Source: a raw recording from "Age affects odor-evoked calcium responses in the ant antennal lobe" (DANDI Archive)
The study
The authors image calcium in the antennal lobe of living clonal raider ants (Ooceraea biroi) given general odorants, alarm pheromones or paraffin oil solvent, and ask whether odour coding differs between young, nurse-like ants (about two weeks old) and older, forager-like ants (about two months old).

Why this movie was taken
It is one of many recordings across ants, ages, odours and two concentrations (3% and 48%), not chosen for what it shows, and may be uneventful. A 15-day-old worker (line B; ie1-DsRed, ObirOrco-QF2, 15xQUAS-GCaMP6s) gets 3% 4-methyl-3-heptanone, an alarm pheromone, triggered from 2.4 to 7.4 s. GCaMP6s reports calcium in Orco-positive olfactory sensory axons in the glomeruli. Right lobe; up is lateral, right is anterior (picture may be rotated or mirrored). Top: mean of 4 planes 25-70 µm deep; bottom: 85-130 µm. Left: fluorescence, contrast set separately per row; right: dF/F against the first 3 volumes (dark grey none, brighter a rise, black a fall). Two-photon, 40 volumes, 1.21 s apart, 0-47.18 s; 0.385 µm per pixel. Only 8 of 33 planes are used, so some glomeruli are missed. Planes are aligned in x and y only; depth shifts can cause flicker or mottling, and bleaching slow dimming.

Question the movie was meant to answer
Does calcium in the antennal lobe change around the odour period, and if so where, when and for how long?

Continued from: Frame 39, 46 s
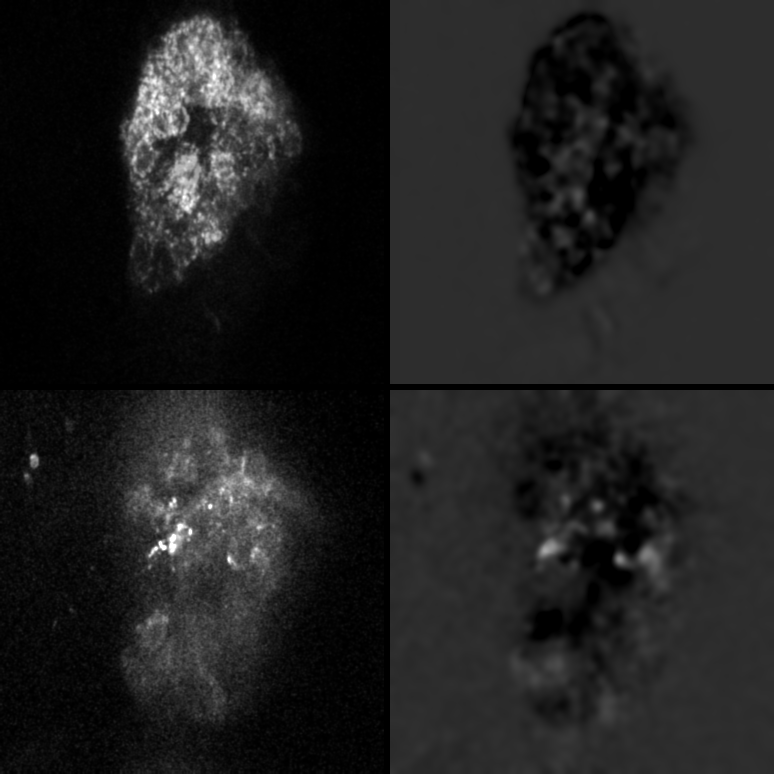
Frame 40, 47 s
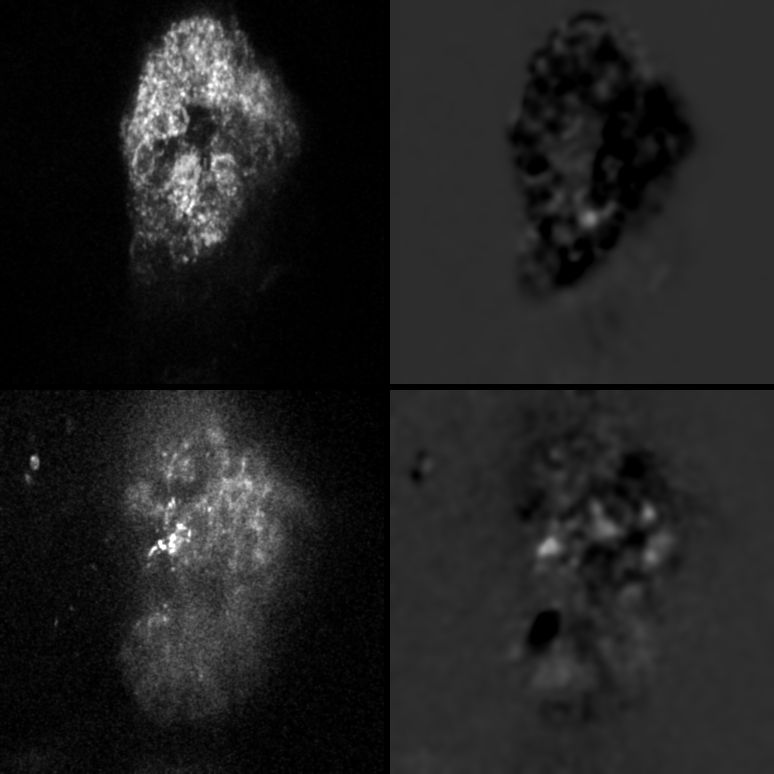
The sensory axons end the recording about 40 s after odour offset, still with changes that fit shifting tissue better than pheromone-driven firing. The two compact anterior sites from 46 s do not simply strengthen: the more medial one loses its bright punctum, while new gains appear more laterally and in the central deep neuropil, where axon texture becomes fuller. Firing could move between glomeruli like this, but the shallow anterior and medial margins fade in the same volume, as they did at 10 s. The deep medial neuropil stays below baseline this time, so shallow loss of this kind does not by itself produce the large medial rise seen then.

The posterior-medial ring collapses to a few axon fragments, leaving its deficit compact and deep, and the thin medial fibre disappears. One shallow spot brightens beside the central glomerulus, but a single last volume cannot show that it persists.

Only the posterior bundle stays raised, since about 34 s, so slow drift or late spontaneous firing remains possible there. The deep medial and anterior rise from 7 to 19 s therefore remains the one good candidate for a response to this low dose, with its size and exact end blurred by movement.

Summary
Olfactory sensory axons from the antenna bring receptor-specific input to glomeruli. Odour-driven spikes should open calcium channels in their terminals and brighten GCaMP6s. Before the odour, shallow glomeruli show axon rims around darker cores, with one central glomerulus more solidly filled. Deep medial and anterior neuropil rises at 7 s, holds 25-30% above baseline to about 12-13 s, drops for one volume at 15 s, returns at a lower level from 16 s and ends by 21-22 s. A compact strip between these territories follows the same course at about 60%. Later medial gains are small, about 7% at 28 s. Lateral deep glomeruli often change in the opposite direction and peak at 41 s, and a posterior axon bundle gains signal from 34 s. Labelled strands, rims and outside fibres appear or vanish with these rapid swings, so tilt or depth movement probably causes them, with bleaching likely adding to the shallow dimming. The long deep rise is probably at least partly calcium.

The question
Probably yes, in the deep lobe. The medial and anterior rise starts about 5 s after the trigger and lasts about 12 s, outliving the odour. Later volumes whose shallow structure looks most similar show no such gain (medial about 5% below baseline, against 25-30% above). In a second trial of this pheromone the same ant's deep medial neuropil also rises from 7 s, but not in its 3% ethanol trial, and two other young ants given 3% of it show deep medial rises, strong in one and focal in the other. Against this, the rise is broad, movement rides on it, and the pheromone could itself make the ant move; no solvent trial was compared. No shallow glomerulus shows a secure response, but a weak one could be masked or unsampled. One young ant cannot address age.

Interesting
1. The central shallow glomerulus stays more solidly labelled than its rim-labelled neighbours. Its sensory axons may penetrate the core, or be denser or more active at rest. The difference is clear, its cause uncertain. Membrane-labelled axons, synaptic markers and high-resolution stacks would test this.

2. The posterior axon bundle stays raised from about 34 s as its strand changes shape. Slow drift is more likely than sustained spontaneous firing; confidence in firing is low. A calcium-independent fluorophore imaged in the same axons, with three-dimensional registration, would separate them. Blocking spikes would test firing.

3. The deep rise starts late and outlasts the odour. Odour may arrive and clear slowly at the antenna, or terminals may clear calcium slowly; alternatively the alarm pheromone may provoke muscle contractions that tilt the lobe. I am moderately confident that part is calcium, and less sure how much. Measuring odour concentration at the antenna, filming the body, and solvent trials with all planes registered in three dimensions would separate these.

